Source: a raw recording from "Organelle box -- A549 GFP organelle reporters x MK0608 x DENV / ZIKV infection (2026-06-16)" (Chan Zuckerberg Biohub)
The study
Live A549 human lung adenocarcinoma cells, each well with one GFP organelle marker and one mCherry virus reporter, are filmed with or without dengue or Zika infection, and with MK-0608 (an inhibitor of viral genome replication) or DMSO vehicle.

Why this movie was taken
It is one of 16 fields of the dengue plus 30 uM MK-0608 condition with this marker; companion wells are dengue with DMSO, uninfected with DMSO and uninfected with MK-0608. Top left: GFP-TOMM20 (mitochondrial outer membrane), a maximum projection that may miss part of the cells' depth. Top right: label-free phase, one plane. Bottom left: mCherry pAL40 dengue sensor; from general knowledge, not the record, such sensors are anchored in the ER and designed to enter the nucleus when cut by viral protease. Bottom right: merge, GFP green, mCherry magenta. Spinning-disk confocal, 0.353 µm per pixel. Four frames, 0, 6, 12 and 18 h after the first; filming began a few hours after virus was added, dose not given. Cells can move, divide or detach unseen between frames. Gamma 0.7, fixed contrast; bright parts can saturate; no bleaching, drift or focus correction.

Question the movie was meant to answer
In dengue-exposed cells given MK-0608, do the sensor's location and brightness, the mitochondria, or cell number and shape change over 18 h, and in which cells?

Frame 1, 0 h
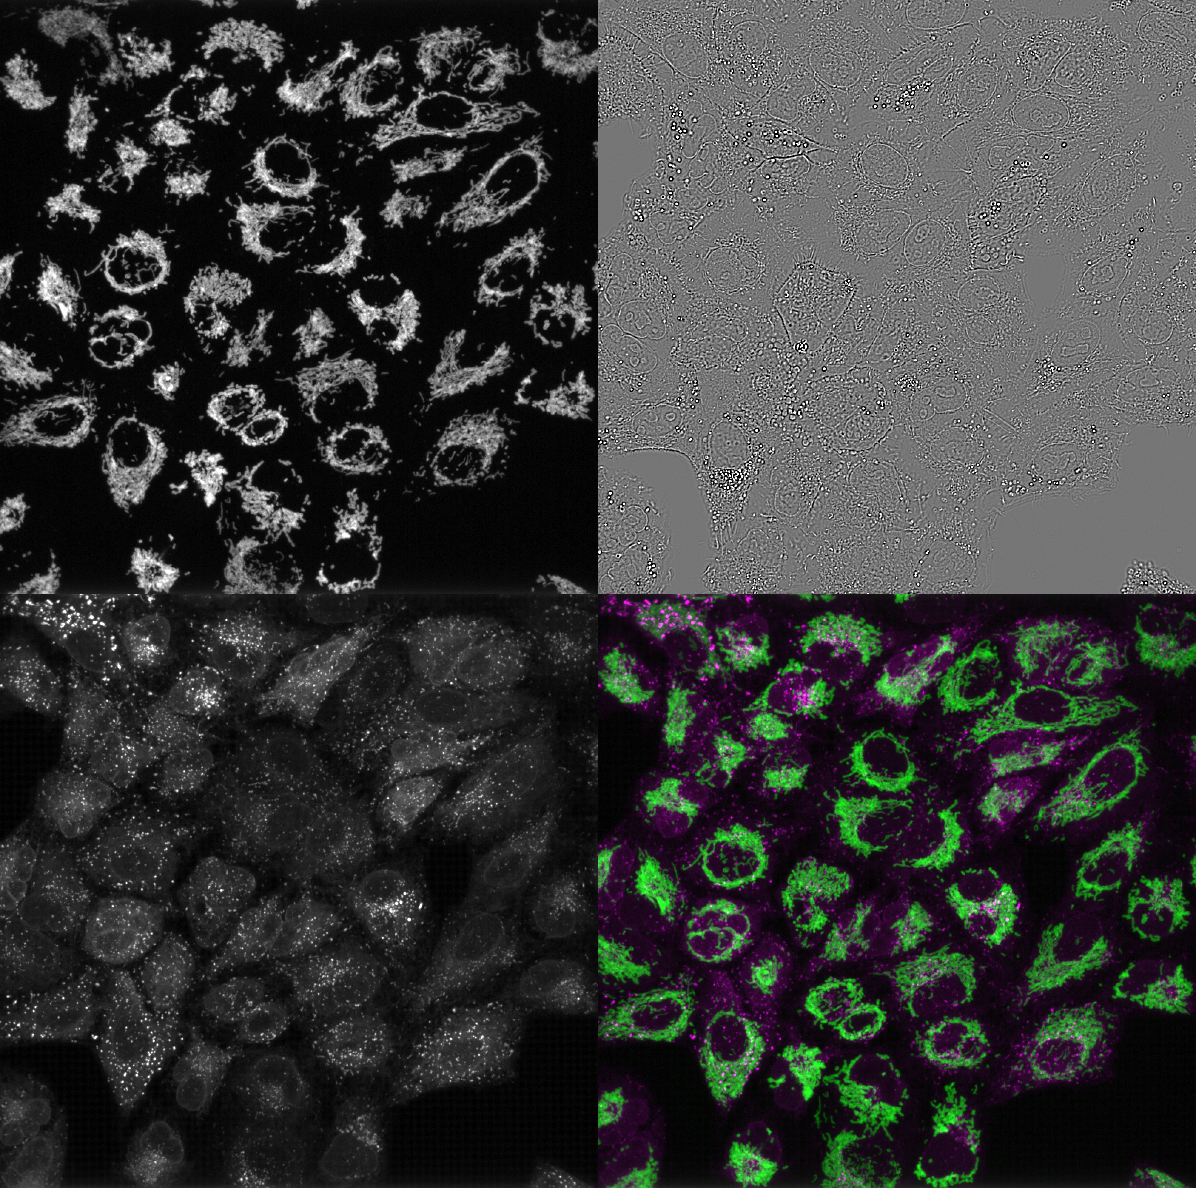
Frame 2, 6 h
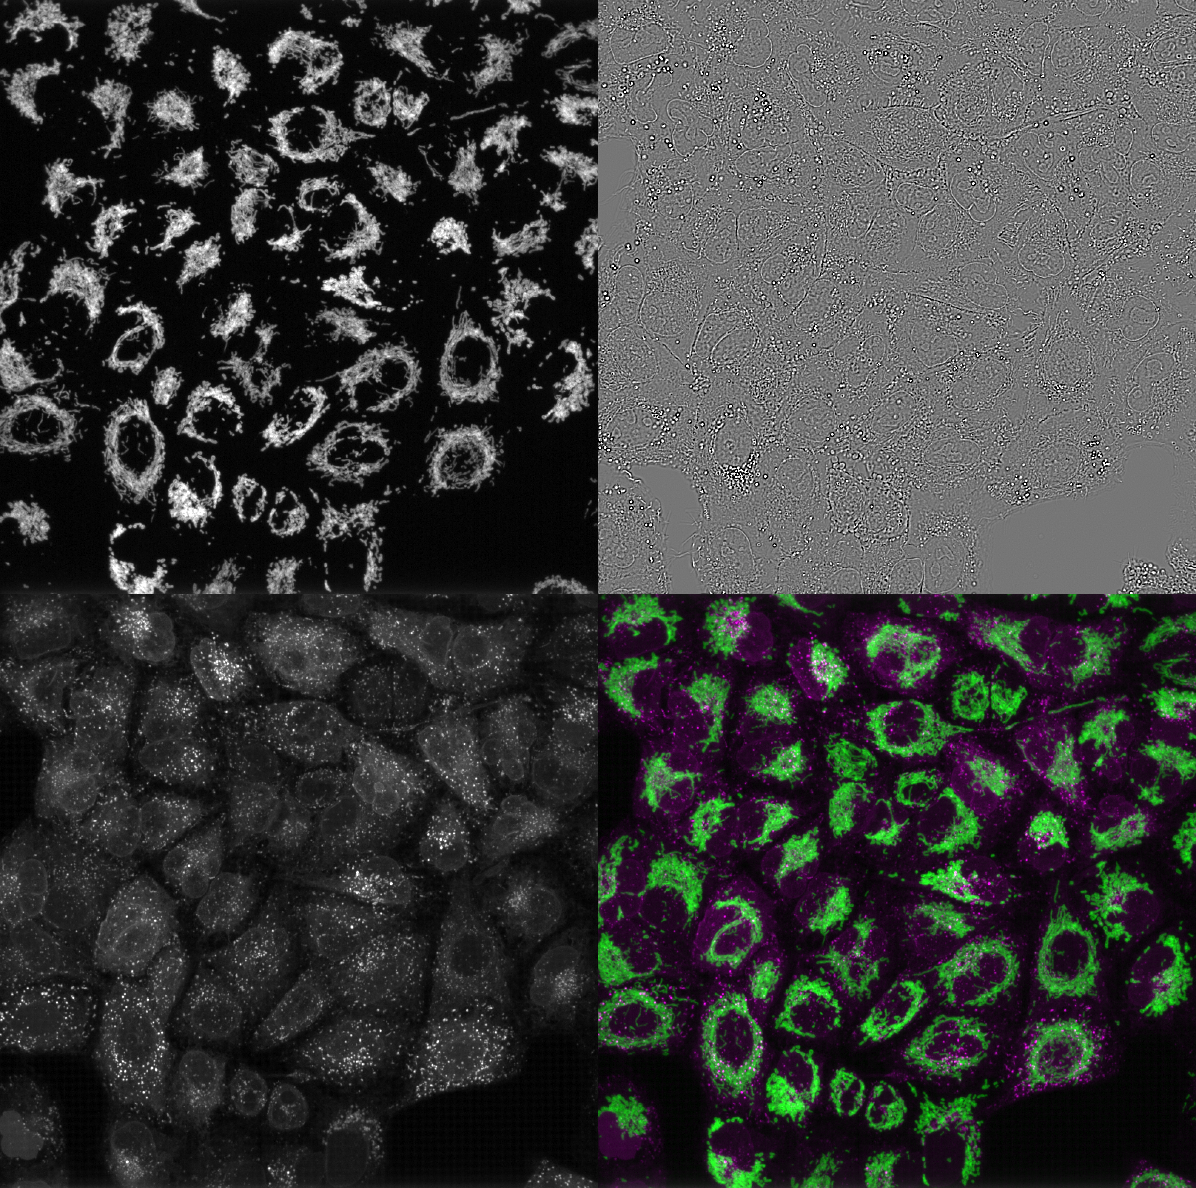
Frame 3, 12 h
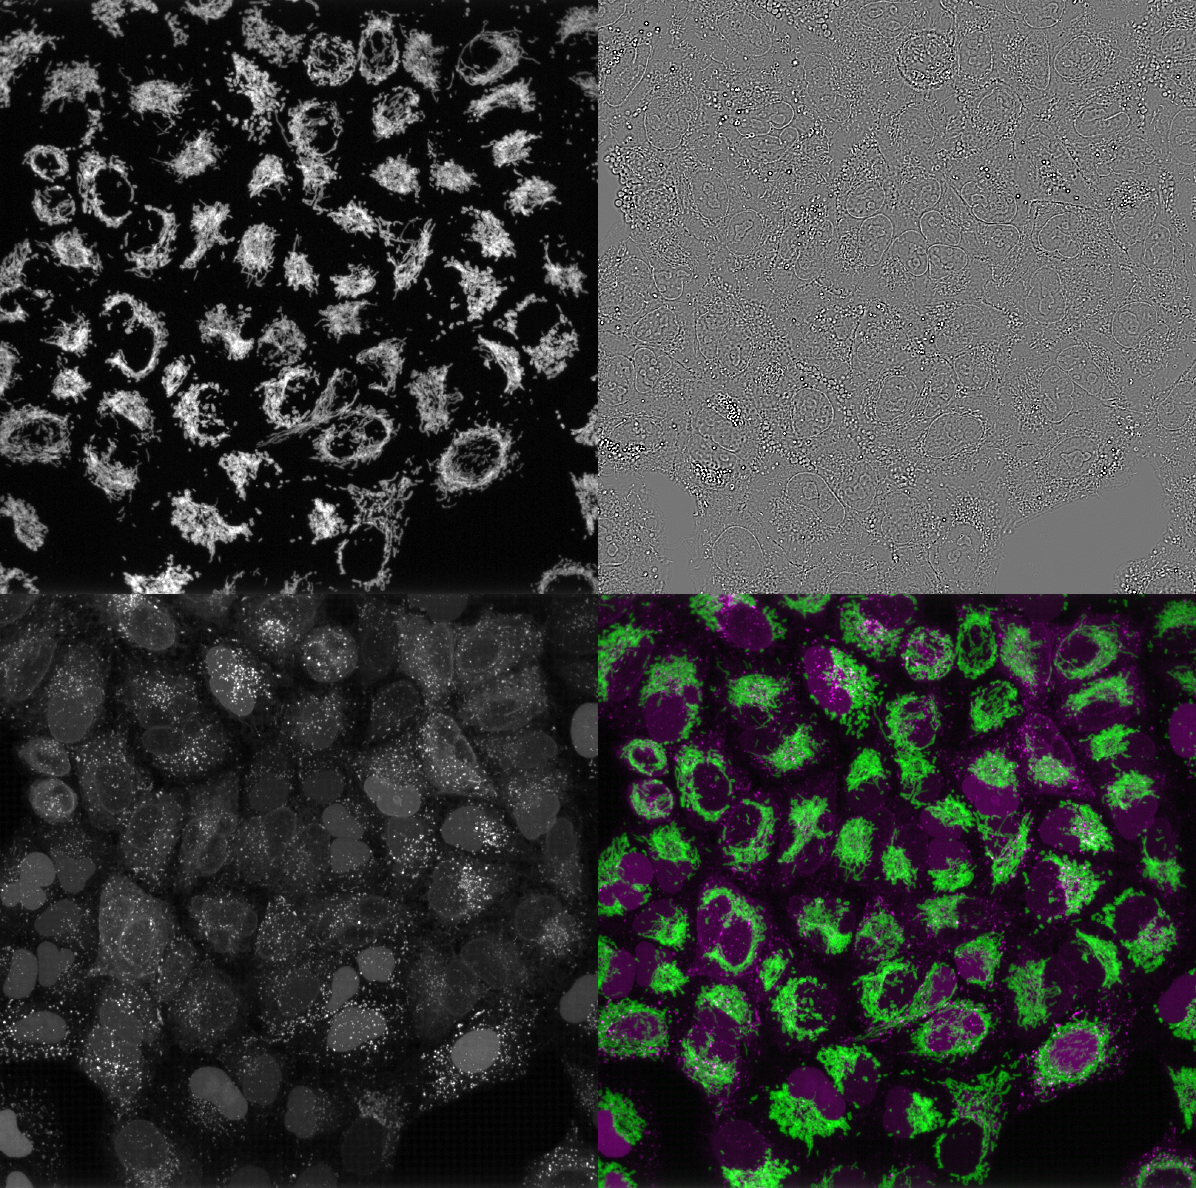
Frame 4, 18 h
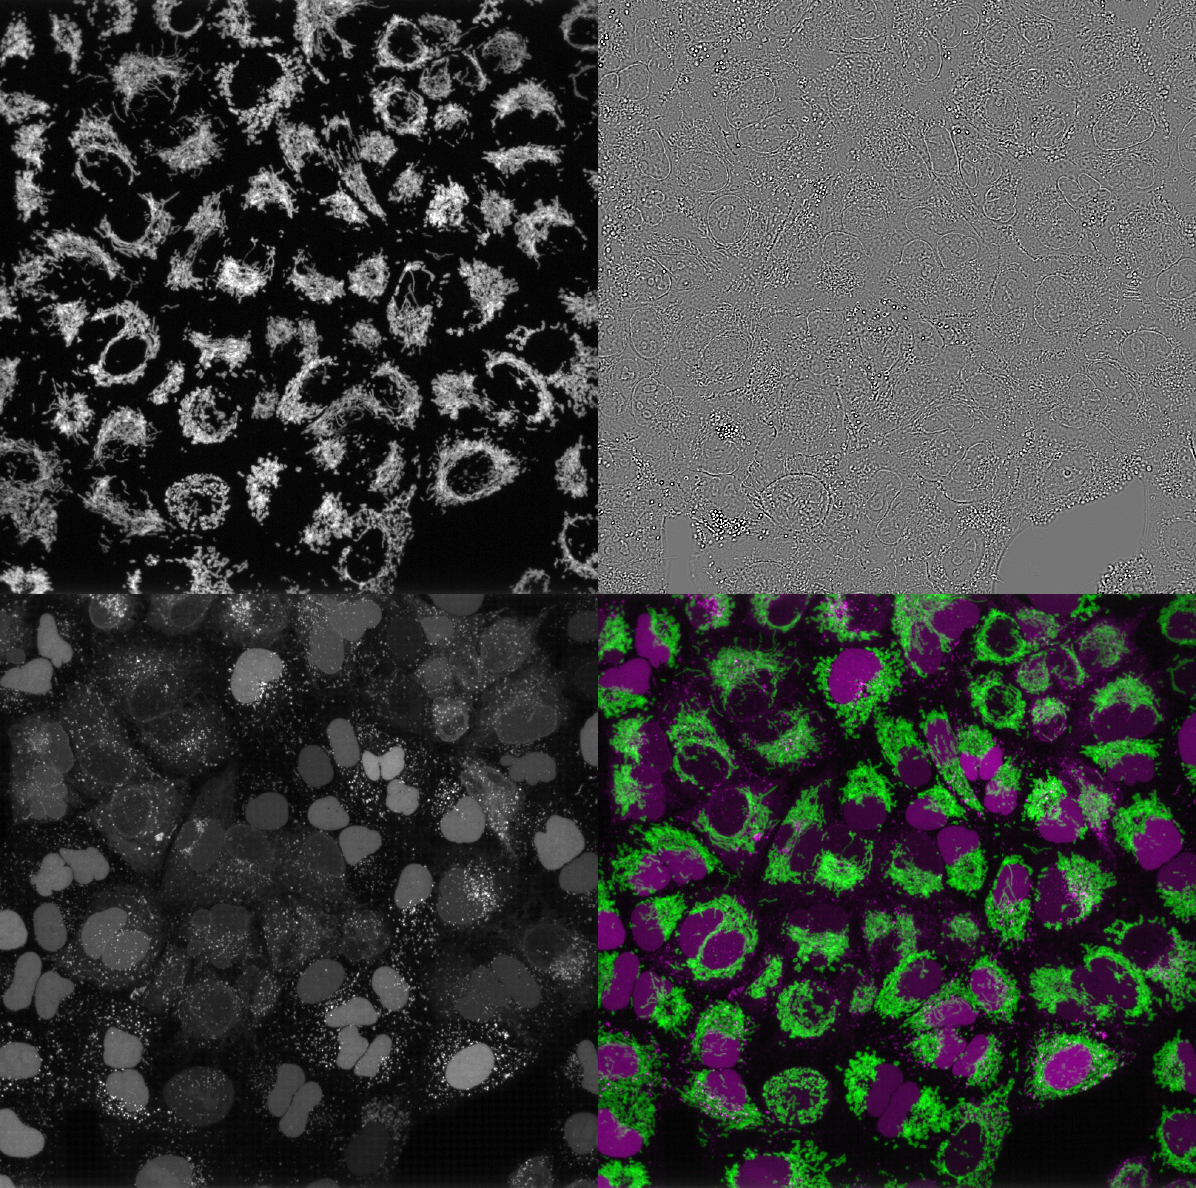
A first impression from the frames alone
Dengue sensor reaches the nucleus despite 30 µM MK-0608, about 6 h later than in vehicle. Seen: one nucleus is evenly filled with mCherry at 6 h, about a third at 12 h (roughly 23 of 65) and about two thirds at 18 h (roughly 52 of 79). Companion fields, as recorded in the notes: uninfected wells with or without drug do not fill, and an infected vehicle field had about 40% filled nuclei at 6 h and nearly 80% at 12 h. Known: a replication inhibitor should leave translation of incoming genomes intact. Inference: protease accumulates slowly, either because polymerase inhibition is incomplete or the drug is slowly activated or depleted, or because incoming RNA is translated for a long time. The rise is late and still climbing, which fits escaping replication somewhat better than a one-off burst of translation.

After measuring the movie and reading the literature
Antiviral drug delays, but doesn't stop, dengue sensor
In two fields of one dengue-exposed well given the replication blocker MK-0608, a viral-protease sensor still filled most cell nuclei by 18 hours, roughly 4 to 9 hours later than in two fields of an undrugged infected well, and not in two uninfected fields.

No test here separates drug from well, or replication from translation: there is one well per condition and no viral RNA, protein or titre. What follows is a firm observation with an inferred cause.

Dengue makes a protease that is thought to cut an ER-tethered mCherry sensor, which then enters the nucleus. In D2_12, given MK-0608, no nucleus is clearly filled at 0 h and one is at 6 h. At 18 h 45 are clearly filled, against roughly 25-30 unfilled and several partial ones. A sparser field of the same well, D2_5, has about 33 of 41 filled at 18 h. A plateau detector gives 2, 2, 18, 45 and 0, 1, 13, 29 for these drug fields, and 0, 11, 33-35, 41-42 for two infected vehicle fields. Two uninfected fields stay at 0-2, and at zero when either threshold is tightened.

Normalised to cell area, the drug fields run 4-7 h behind vehicle at 12 h and 7-9 h behind at 18 h. The reader's 'about 6 h' is fair but rests on 6 h sampling, and the widening lag means a slower rise too. Saturation and repeated frames are not an issue. Projection could lay cytoplasm over nuclei but not leave even, sharp nuclei in dark cytoplasm only in infected wells.

Several measurements limit this. The filled/unfilled border is fuzzy: 5 of 17 nuclei called unfilled exceed the hand ratio of 1.6, as do 4 of 15 uninfected ones. Filled nuclei at 18 h in D2_5 are dimmer than in vehicle at 12 h (0.163 against about 0.20). The dense field is the later of the two, so crowding may contribute, though the sparse one is late as well.

Mechanism is inferred. I favour incomplete or slow inhibition. 7DMA, which is MK-0608, has EC50s of 5-15 uM on several flaviviruses, and potency depends on cell type; against this, 11 uM nearly abolished Zika antigen in Vero cells. Translation of incoming genomes alone should start early, but at 6 h drug-treated nuclei are no brighter relative to surroundings than uninfected ones (4 of 26 against 4 of 15 over 1.6), while vehicle nuclei are (27 of 51). That is evidence against, not exclusion. A lower virus dose in well D2 also remains possible.

No source paper exists; the record reports no result. The nearest paper opened used a dengue-protease nuclear reporter with a close relative of this drug and saw dose-dependent loss at 24 h. FlavER shows filling without drug from about 8 h. What is left as new is a time-lapse example of late, widespread filling under MK-0608. A partial antiviral shifting such a readout is expected, so I score it low. A replication-dead genome, a dose series and RNA at matched times would decide.

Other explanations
1. Protease from incoming genomes only, replication fully blocked (about 15%). For: a one-way sensor can accumulate signal from little protease (inference). Against: translation of incoming RNA should begin early and wane, yet no rise over uninfected is seen at 6 h and counts climb steeply from 6 to 18 h. Not excluded: a threshold or slow accumulation could give a late rise, and the 6 h ratio is loose.
2. Lower effective virus dose or later infection in well D2, including crowding (about 17%, could add to the first). For: one well per condition; D2_12 is denser (cell cover 0.85 at 0 h against 0.44-0.60 in vehicle) and lags D2_5 by a further 0.6-2.0 h. Against: sparse D2_5 (0.39) is delayed too, so crowding is not sufficient. A well-level dose difference cannot be tested here.
3. Drug acting on the sensor or host without virus (less than 2%): uninfected+drug field does not fill.
4. Display, projection or imaging artefact (less than 2%): fixed contrast, negligible saturation, controls negative.
5. Cell division releasing or multiplying nuclear signal (less than 3% as cause): no filling in uninfected fields; division of filled cells may inflate late counts.

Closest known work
Nearest: PMC5697845 (opened): DENPADS, a dengue-protease-triggered nuclear-translocation (Cre) reporter in BHK-21 cells, with 2'-C-methyladenosine, a close relative of MK-0608, at m.o.i. 5; signal at 24 h fell dose-dependently and agreed with virus yield. Same: nuclear protease sensor, dengue, same drug class. Differs: bulk enzyme endpoint, other compound and cells, no time course. Left as new: only the time-lapse, image-level case of late but widespread filling under MK-0608 in A549.
PMC9640912 (opened): FlavER, ER-anchored NLS reporter cut by dengue protease; nuclear signal from about 8 h, half maximum about 14 h, none in mock; cleavage tracks NS3. Same: sensor principle (as inferred for pAL40). Differs: no antiviral in the passages read.
PMC4862633 (opened): 7DMA on Zika in Vero; addition can wait to about 10 h with little loss; antigen almost completely blocked at 11 uM. Differs: virus, cells, stronger block.
PMC10076608 (opened): 7DMA on Usutu virus, strong cell-type dependence; titre only.
PMC12057363 (opened): fluoro relative of 7DMA, background. PMC4976923 and PMC10754076 (opened): nothing on this point in the terms searched.

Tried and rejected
A first segmentation picked up perinuclear puncta in uninfected cells (29-47 false objects) and was discarded; grey opening plus a smoothness limit brought uninfected fields to 0-3 over all settings. Exact machine fractions were rejected for want of a nuclear stain; eye counts are rough. Hand-placed nucleus/surround ratios are loose (4 of 15 uninfected over 1.6) and are used only to compare groups; the uninfected points were placed from a smaller image. Cell-by-cell onset fitting was not attempted with four frames. Mitochondrial change was not tested. D2_13, D2_10, A2_4 and B2_8 could not be opened (limit of five). A further search on drug potency was refused.

